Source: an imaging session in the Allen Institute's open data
# Strong gratings quiet most interneurons in the upper visual cortex of one mouse

A stronger stimulus might be expected to recruit more inhibitory neurons. In this patch of primary visual cortex, once a brief onset response had passed, it did the opposite. Of 462 interneurons, 86% became less active as a drifting grating gained contrast, and only 5% became more active. Faster drift quieted the population further. So did tilting the grating: all four oblique directions left the cells less active than horizontal or vertical motion did. And when the mouse stood still, a grating could set the same cells pulsing together about five times a second, at a pace that depended on the stimulus.

## The circuit and the experiment

Cortical interneurons release GABA and fall into a few families. Parvalbumin (PV) cells inhibit the cell bodies of excitatory neurons, and somatostatin (SST) cells inhibit their dendrites. VIP cells mainly inhibit SST cells. Neurogliaform cells, common in layer 1, spread slow inhibition through their surroundings. Because these families also inhibit one another, driving one can silence the rest.

In this adult female mouse, the fast calcium indicator jGCaMP8s was targeted to all the families at once. Cell types were not identified, so every type named below for a recorded cell is a guess. The cells lay in a column 400 µm wide, sampled at eight depths from 28 to 298 µm, which spans layer 1 and layer 2/3. Cells seen at two depths count once, although a few percent, mostly in the deepest plane, may be optical echoes of cells in another plane. Activity is given as ΔF/F, the percentage by which a cell's fluorescence exceeds its own baseline, and differences are in percentage points.

The mouse had no task. For an hour it watched 1,094 gratings, presumed to fill the screen, each drifting for 2 s in one of eight directions, with 1 s of grey between them. Two blocks varied contrast from 5 to 80% at a drift rate of 1 Hz. Two others varied drift rate from 1 to 15 Hz at 80% contrast. There were also 26 blank trials and six minutes of grey screen. The mouse ran on 612 trials, typically near 50 cm/s, and stood still on 400.

The logged stimulus times were 20 s early and have been shifted to match the responses. The log gave only a code for each grating, so contrasts, rates and directions are inferred from the order of the codes. The cells support that reading. Opposite directions evoked similar patterns, and the one grating common to both kinds of block gave the same mean signal in each, averaged over running and rest.

## Contrast and speed turn the majority down

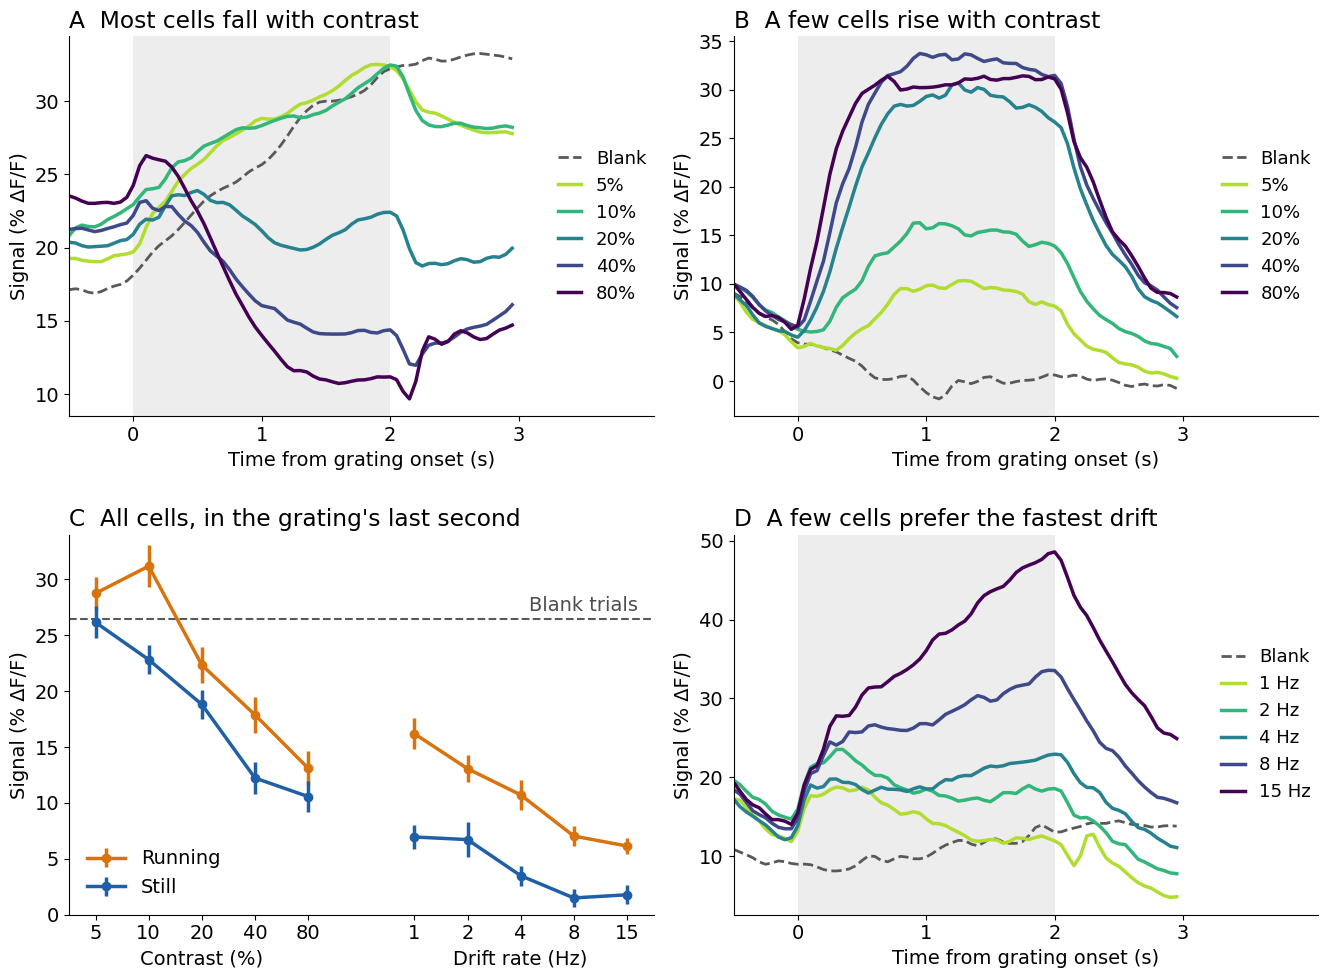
Activity in the last second of the grating fell with contrast in 399 cells (panel A). The population averaged 27% ΔF/F on blank trials, about 29% at the two lowest contrasts and 13% at the highest. Fast drift took it down to 5% (panel C). This was suppression below the grey-screen level: 282 cells were less active at 80% contrast than on blank trials, and 382 were less active at 15 Hz. The climb during faint gratings was mostly recovery from the previous grating, since blank trials showed it too. Faint gratings themselves had a mixed effect, and at 10% contrast 160 cells were above their blank level and 80 below it.

The suppression took time. In the running mouse, a strong grating first lifted the population for about a quarter of a second. The gap between strong and weak gratings reached half its final size after 0.75 s, a figure that includes the slow decay of the calcium signal.

Locomotion does not explain the effect. It was present in 369 cells on running trials alone and in 368 on still trials alone. Each cell's dependence on contrast repeated in the second half of the session (correlation 0.83). It survived in 370 cells when the glow of the surrounding axons and dendrites, the neuropil, was subtracted in full. Dilating blood vessels can dim fluorescence, but they are an unlikely main cause. Some cells brightened while the rest dimmed, and the population rebounded from 5% to 14% within 0.3 s of the end of the fastest grating. After a strong slow grating, however, it stayed low through the following second of grey.

Suppression by strong gratings is known in VIP cells (Millman et al., 2020). Its reach here is the surprise. It included 39 of the 40 cells in the top plane, in layer 1, and far more cells overall than the VIP family could supply. In a study of molecularly identified interneurons, using gratings of several sizes, most families were mainly excited (Bugeon et al., 2022).

One candidate mechanism is surround suppression. A large grating is known to give a cortical neuron less excitation and less inhibition than a small one does (Ozeki et al., 2009; Adesnik, 2017). If local excitatory neurons are held below their grey-screen level, the many interneurons that draw their drive from them will fall too. Grating size was not varied and excitatory cells were not recorded, so this remains a guess.

## Two small groups go the other way

Twenty-four cells rose with contrast (panel B above). They sat at baseline on blank trials, reached 28% ΔF/F at 20% contrast and changed little beyond that. They were quick, with their preference for strong gratings half developed in 0.2 s. Running doubled their response, from 15 to 29 points. They made up 13% of the cells in the two deepest planes and 3% of those above, and none lay in the top plane.

This profile fits SST cells, which prefer large, high-contrast gratings and respond more during running (Millman et al., 2020; Dipoppa et al., 2018). SST cells inhibit excitatory cells and most other interneurons, so they are an obvious candidate source of the suppression. In the running mouse, trials on which these cells rose more from their level just before the grating tended to be trials on which the majority fell further (correlation −0.30). Two results argue that they are not the whole story. The same link was missing at rest (+0.19). And as drift sped up from 1 to 15 Hz, their signal fell from 34% to 14%, yet the suppression of the majority deepened.

The most unusual cells were 15 that preferred the fastest grating, which swept by at 375 degrees per second and quieted almost everything else (panel D above). Their mean signal rose from 13% at 1 Hz to 42% at 15 Hz, and it kept climbing for the full two seconds. They too depended on locomotion, reaching 54% in the running mouse and 20% in the still one. The preference was stable: all 21 cells that showed it by a looser test in the first half of the session still favoured 15 Hz over 1 Hz in the second.

These cells lay between 110 and 298 µm, and five also belonged to the group that rose with contrast. One, at 110 µm, changed sign with speed. From 72% on blank trials it dropped to 30% for slow gratings and rose to 128% for the fastest. A guess is that these cells receive input tuned to rapid motion and take over some of the work of suppression at high speeds.

## Oblique gratings leave the population lower

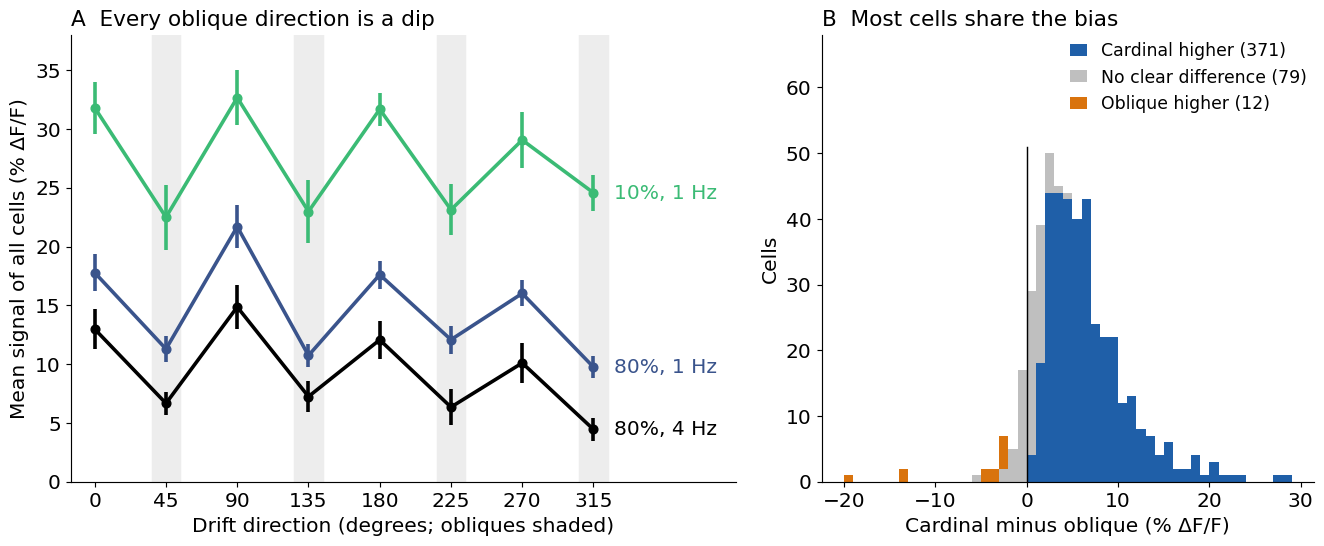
The interneurons shared a zigzag in their direction tuning. Activity was higher for the four cardinal directions (horizontal and vertical motion) than for the four obliques in 371 cells, and the reverse held in only 12. With the trial labels shifted in time, no more than nine cells showed either bias.

The mean difference was 5.4 points, about as much as doubling the contrast from 20 to 40%. It was already 8 points at 10% contrast. It appeared in all four blocks, during both running and rest, and in 302 cells after full subtraction of the neuropil. It shrank to under 2 points at 8 and 15 Hz, where most cells were already near baseline.

For the typical cell this shared pattern outweighed ordinary tuning. The four-peaked zigzag accounted for a median 55% of the variation across directions. A preference for one orientation accounted for 22%, and a preference for one direction for 9%.

Mouse visual cortex is known to contain more neurons tuned to cardinal orientations than to obliques, and mice discriminate cardinals better (Roth et al., 2012; Wiesbrock et al., 2022). An interneuron that pools many excitatory neighbours would average away their individual preferences and keep the bias they have in common. That is the likeliest source of the zigzag. Extra inhibition from the contrast-driven cells is less likely, because as a group they did not favour obliques: only four did, or six with the neuropil subtracted in full. One session cannot exclude a difference in how the screen displayed oblique gratings, or in how the eyes followed them.

## At rest, gratings set off a 5 Hz rhythm

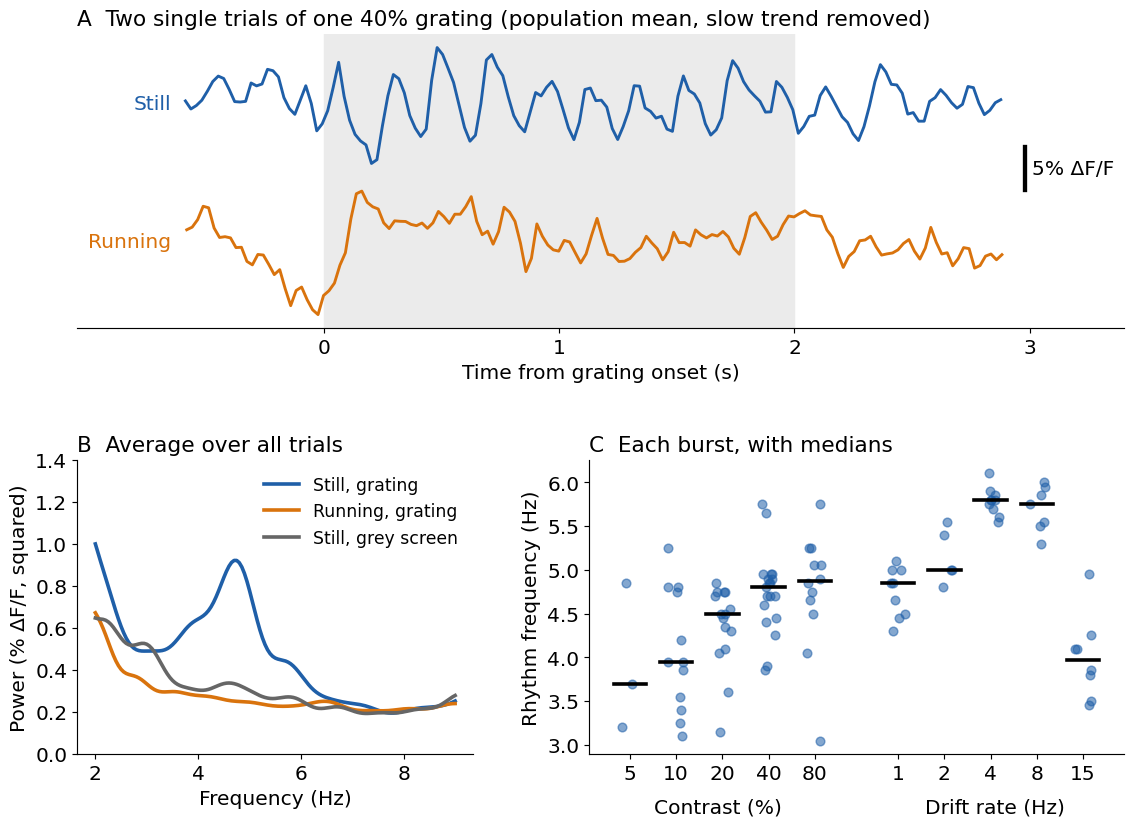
On some trials the population pulsed in unison while the grating was on. Panel A shows one of the clearest cases. Each cell was sampled only 11 times a second, so the rhythm is resolved by pooling depths that were scanned in turn. A burst here means a 3.5 to 6 Hz oscillation larger than that seen on 99% of running trials. Bursts occurred on about 100 of the 400 still trials, or half as many by a stricter measure, but in only 3 of 75 comparable stretches when the still mouse faced a grey screen. They therefore depended on both rest and a stimulus. They were somewhat more common after at least 30 s without running (roughly 30% of trials) than earlier in a rest (20%).

The median frequency was 4.8 Hz, and the population signal swung by about 2 points either way. In all, 272 cells (59%) were locked to the rhythm, every one of them within a quarter cycle of the population. Locking was most common at 238 and 268 µm, where at least 80% of cells took part. The neuropil pulsed too, and subtracting it in full left 157 locked cells, so the exact share is uncertain. Movement of the brain should brighten some cells and dim others, and should be worst during running. The rhythm showed neither feature.

The stimulus changed the pace without dictating it (panel C). The rhythm sped up from about 4.0 Hz at 10% contrast to 4.5 Hz at 20% and 4.9 Hz at 80% (rank correlation 0.45 over 61 bursts). Gratings drifting at 4 and 8 Hz both produced about 5.8 Hz, so the cells were not simply following the passing bars. At 15 Hz the rhythm dropped back to 4.0 Hz. Bursts to these fast gratings mostly faded after the first second, and each drift-rate figure rests on only five to ten of them. The end of a strong, slow grating also set off a short burst, near 3.8 Hz, on about a third of still trials.

Electrical recordings have shown a visually evoked 3 to 5 Hz oscillation in mouse visual cortex that reduces responsiveness (Einstein et al., 2017). Such rhythms have been tied to the loop between thalamus and cortex (Nestvogel and McCormick, 2022) and grow with stimulus familiarity (Gao et al., 2021). This is probably the same phenomenon, although it was more strictly confined to rest than some of that work reports. A guess about the changing pace is that stronger drive shortens the silent phase of each thalamic cycle. The rhythm is not the cause of the suppression, since still trials without a burst also fell with contrast, from 27% to 8%.

## Running cells are fast and rest cells are slow

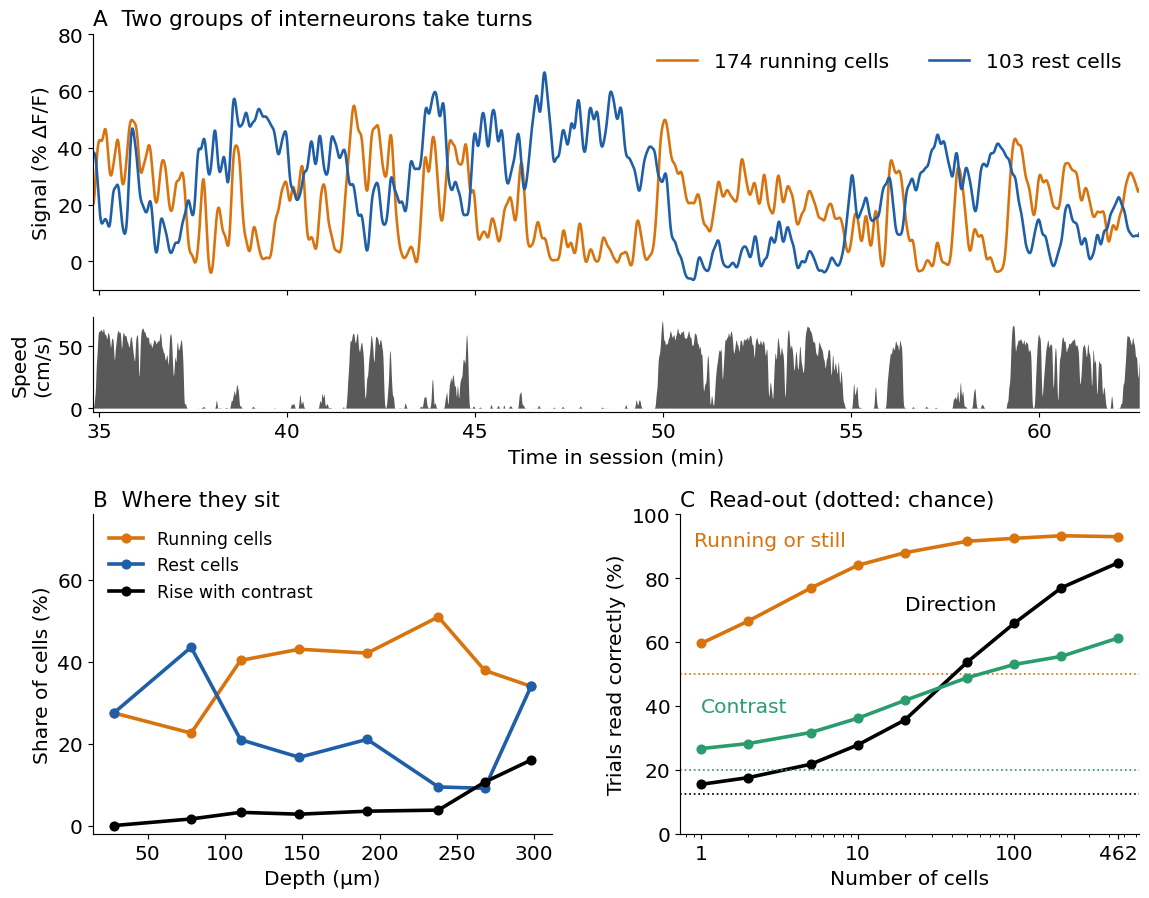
Locomotion split a population that contrast had largely united. It raised activity in 174 cells (38%) and lowered it in 103 (22%). These two ends of a continuous range are here called running cells and rest cells. A cell's relation to running was stable between the halves of the session (correlation 0.88), and more than 85% of each group kept its sign on the grey screen. Both groups were mostly suppressed by contrast: 143 of the running cells and 89 of the rest cells.

The two groups worked on different time scales. Running cells dropped from 27% ΔF/F to 10% in the first ten seconds after a stop and then stayed low. Rest cells averaged about 13% during running, 26% in the first ten seconds of rest and 40% after 30 to 60 s. The typical running cell best tracked the last second of locomotion, whereas the typical rest cell tracked the last 16 s or so. Such a lag is hard to explain by the brain shifting under the microscope. Rest cells were not reliable timers, however. They climbed during six of the eight longest rests, too few to establish a steady ramp.

Rest cells were most common near the lower border of layer 1, where they made up 44% of cells at 78 µm. They fell to 9% at 238 to 268 µm and rose again to 34% in the deepest plane (panel B). They also joined the 5 Hz rhythm more often than running cells did, 75% against 48%.

VIP cells are known to be activated by running and probably make up part of the running group. Their known preference for faint front-to-back motion (Millman et al., 2020) appeared only as a hint. Running cells leaned that way more than rest cells did at 5% contrast but not clearly at 10%, and the mouse happened to run more on front-to-back trials. PV basket cells and one neurogliaform subtype are known to be most active during oscillating rest (Bugeon et al., 2022). They are plausible identities for the deep and the shallow rest cells respectively. The slow time course may reflect arousal signals such as acetylcholine fading after a run, but no pupil measurement was available to test this.

## Suppressed cells still carry the stimulus

Behaviour was easy to read from these cells, and direction took many more of them (panel C above). A linear read-out, trained on one half of the session and tested on the other, told running from rest on 84% of trials with ten random cells and on 92% with 50. The population average managed only 57%, against a chance level of 50%, partly because running cells and rest cells cancel.

For gratings of at least 20% contrast drifting at up to 4 Hz, ten cells identified the direction on 28% of trials, against a chance level of 12.5%. Fifty cells reached 54%, and all 462 reached 85%. The cells suppressed by contrast reached 77% on their own, whereas the population average gave 16%. The neuropil around the cells gave 69% by itself, but the full population still reached 76% with it subtracted in full. Beneath the shared zigzag, about three quarters of the cells kept small preferences of their own, probably inherited from their particular excitatory inputs, and these add up across cells. The full population also identified contrast on 61% of trials and drift rate on 75%, against a chance level of 20%.

No cell was indifferent to the screen. All 462 distinguished among the gratings once running was allowed for, and none did so with the trial labels shifted. Of these, 452 carried stimulus information beyond that in their surrounding neuropil, and the other ten were mostly noisy cells. Cells too dim to detect are missing from this count, and a test that looked only for increases above the blank level would have missed most of the responses.

## What this says about the circuit

In this mouse, the upper-layer interneurons were most active when the screen was blank or faint. A strong grating shifted activity from that broad population to a few dozen mostly deeper cells. Which members of the majority were active, and whether they pulsed together, depended on behavioural state. Calcium in cell bodies does not measure inhibition at synapses, and it may under-report fast-spiking cells, so the few driven cells could still deliver a great deal of inhibition. Their molecular identities would be the most useful thing to learn next.

